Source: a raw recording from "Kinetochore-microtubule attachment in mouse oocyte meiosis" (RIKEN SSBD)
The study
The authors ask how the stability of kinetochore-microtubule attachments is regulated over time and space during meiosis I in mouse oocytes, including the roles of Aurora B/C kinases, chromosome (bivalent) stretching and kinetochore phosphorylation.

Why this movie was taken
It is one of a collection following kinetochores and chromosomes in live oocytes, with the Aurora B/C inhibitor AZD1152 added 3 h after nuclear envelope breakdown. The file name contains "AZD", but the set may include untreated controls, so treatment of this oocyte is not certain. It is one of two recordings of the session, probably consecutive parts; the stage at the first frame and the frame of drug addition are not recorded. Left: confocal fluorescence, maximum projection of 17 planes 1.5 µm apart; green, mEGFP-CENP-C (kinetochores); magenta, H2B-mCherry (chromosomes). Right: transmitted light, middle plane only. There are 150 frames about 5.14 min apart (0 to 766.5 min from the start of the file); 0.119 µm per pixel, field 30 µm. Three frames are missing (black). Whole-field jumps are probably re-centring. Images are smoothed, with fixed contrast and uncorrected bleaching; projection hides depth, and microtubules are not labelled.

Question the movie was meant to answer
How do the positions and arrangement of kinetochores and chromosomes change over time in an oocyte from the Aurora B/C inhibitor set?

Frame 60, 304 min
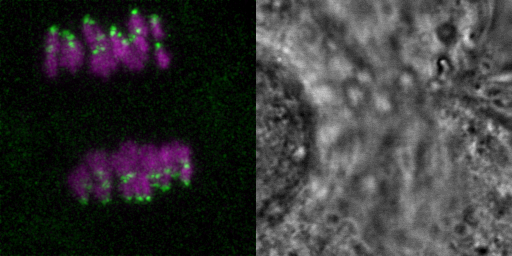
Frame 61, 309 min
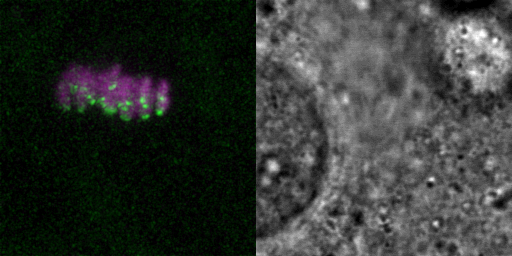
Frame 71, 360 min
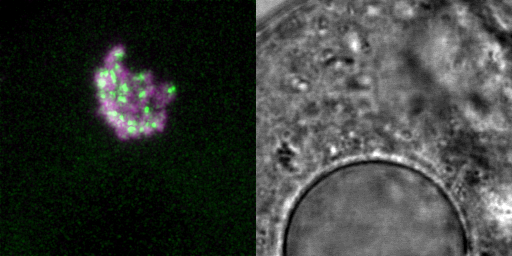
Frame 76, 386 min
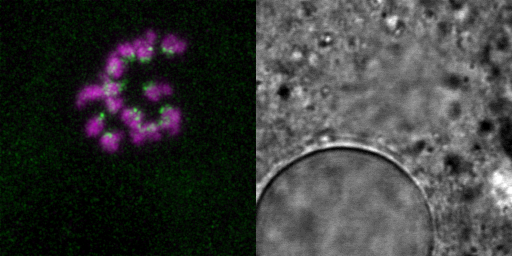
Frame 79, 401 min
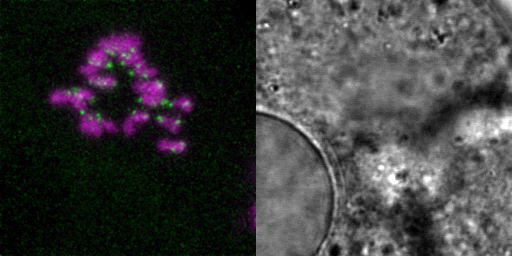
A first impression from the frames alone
CENP-C transiently coats whole chromosomes between the divisions. Seen: CENP-C signal appears over the arms at 309 min, is strong at 324-360 min and is largely gone by 370-386 min. The earlier notes measured a more than tenfold rise while H2B less than doubled. Established: CENP-C is mainly a centromere protein, and CDK1 activity falls between the two meiotic divisions. Inference: loss of CDK1 phosphorylation may unmask general chromatin or DNA binding, and CDK1 return may strip it. If so, the coat is a usable live clock for the interkinesis window. Excess tagged protein may exaggerate it.

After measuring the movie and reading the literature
A centromere protein briefly coats whole egg chromosomes
In three of three filmed mouse eggs leaving the first meiotic division, a fluorescent protein that normally marks centromeres became more abundant along whole chromosomes for roughly an hour and then fell again; the effect was strong in one egg and weaker in two, and its cause was not tested.

What is not known comes first: nothing here measures or changes CDK1 or Aurora B/C, and there is no endogenous CENP-C stain or GFP-only control. The finding is about where a tagged protein goes, not why.

CENP-C marks centromeres. In the main oocyte it stays in kinetochore spots through meiosis I. Minutes after homologues separate it also appears along the arms of the retained set, holds for about 50 min, and mostly leaves as chromosomes individualise. With spots masked, arm green goes from 6 to about 95 while H2B goes from 85 to 127; the ratio goes from 0.076 to 0.77 and back to 0.15, and six segmentation settings agree.

Could the projection make this? Partly. All planes are flattened, so kinetochores above and below overlap the arms. A strict model gives 18 units (max 31), and an extreme one 41 (max 58), against 95 seen. It cannot explain all of it. Leakage of mCherry is at most about 0.11 of H2B, and the ratio falls more than threefold in frames 71-74 at steady area and H2B.

The rise and fall occurs in 3 of 3 oocytes that leave meiosis I. In L12 and L14, where a polar body forms and regresses, it is only 1.6-1.8-fold, because arms already carry signal. In L12 part of the early ratio rise is a dip in H2B; in L14 the onset is in black frames and the decline is gradual, passing half-height before chromosomes individualise. Completed cytokinesis was not needed in these two.

The CDK1 idea fits the timing: anaphase I begins about 10 min before cyclin B1 is lowest (PMC6168559). Against it, a prophase oocyte, also low in CDK1, has no arm signal, and L12 and L14 have arm signal in both M phases. That signal grows during meiosis I only in these two, perhaps because Aurora B/C was inhibited, perhaps because expression rose. Excess tag may be required in all three.

The nearest paper opened, PMC6680117, filmed the same kind of reporters through this window but used CENP-C only as a position marker in the passages read; its movies were not seen. The source's full text was not available; its record is silent. What is left as new is the measured, transient arm signal. It is strong and sharp in one oocyte, so it is not yet a general clock for interkinesis.

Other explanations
1. Excess tagged protein spilling onto chromatin: likely a contributor (about 60%). Alone it does not explain the rapid fall between frames 71 and 74 in main at unchanged area. Not testable here.
2. Aurora B/C activity leaving chromosomes at anaphase, as main cause: about 25%. For: in the two oocytes whose cytokinesis fails, ratio climbs during meiosis I (0.13 to 0.39; 0.165 to 0.5), but is flat near 0.075 in the one that divides. Against: treatment is unrecorded, expression may simply be rising, n is 2 against 1, and the signal still rises at exit and falls later there.
3. Crowding of kinetochores in compact chromatin: certainly contributes (modelled at about a fifth of the main peak, at worst about 60%; about a third of L14 frame 30); as full cause about 5% in main.
4. Compaction raising projected brightness or trapping protein: about 5% as sole cause in main, about 15% in L14, where green and H2B peak together at frame 30. Ratio and compaction dissociate later in both.
5. CENP-A or its loading machinery recruited along arms: about 7%. Ectopic CID does recruit CENP-C in Drosophila oocytes (PMC10721191), but the fall takes only about 15 min.
6. Bleed-through, gain change, spliced frames: under 2%.

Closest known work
Nearest: PMC6680117 (opened, passages only; figures and movies not seen). Same: EGFP- or 2mEGFP-CENP-C with H2B-mCherry from injected mRNA, live mouse oocytes from anaphase I to metaphase II; anaphase onset to interkinesis 40±7 min, interkinesis 40±7 min with partial decondensation. Differs: CENP-C is used only to locate centromeres; the passages retrieved, including a search for 'arms', mention no arm signal. Its Figure 1 and Movie EV1 may show it unremarked. Left as new: the measured arm signal and its time course.
PMC8942963 (opened, passages): chicken DT40; CENP-C mobile in interphase, immobile in mitosis; cites CDK1 phosphorylation as promoting CENP-A nucleosome binding (Watanabe 2019, Ariyoshi 2021, not opened). No chromatin coat in the passages read.
PMC10721191 (opened, passages): Drosophila oocytes; overexpressed CID recruits CENP-C to ectopic chromatin; not transient.
PMC6883791 (opened, passages): excess CENP-C compacts CENP-A chromatin; its central domain did not cluster H3 arrays, which does not support general-chromatin binding by that domain.
PMC2652116 (opened, passages): male mouse interkinesis, reloading of INCENP, Aurora B, SGOL2, MCAK; no CENP-C arm staining in the passages read.
PMC7438335 (abstract only): BAF leaves chromatin when phosphorylated and rebinds at mitotic exit; same logic, other protein.
PMC6168559 and PMC4418673, opened, passages: CDK1 dips at meiosis I exit.

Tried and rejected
- First two scripts failed and were redone.
- Whole-mask green mixes kinetochores and arms; replaced by spot-masked signal, then checked over six settings.
- First crowding model was too lenient; the stricter one raises the possible contribution from 8.5 to 18, at worst 41-58, of 95 units. Both reported.
- A maximum of more planes of noise adds only about 11 units for 8 planes at an assumed SD of 8.
- 'Tenfold' as a precise value: rejected, the baseline lies within spot blur.
- Comparing absolute values across movies: rejected, contrast is set per movie.
- Coat on the polar-body set at the peak: not testable, out of view. At frame 60 both sets are equally low (9.7 and 10.0).
- Aurora B/C inhibition loading arms in meiosis I: kept only as a lead.
- A universal interkinesis clock: rejected on these data; strong and sharp in 1 of 3 only.
- Ten searches, the last on mitotic-exit spreading, found no report of CENP-C on arms between the divisions.

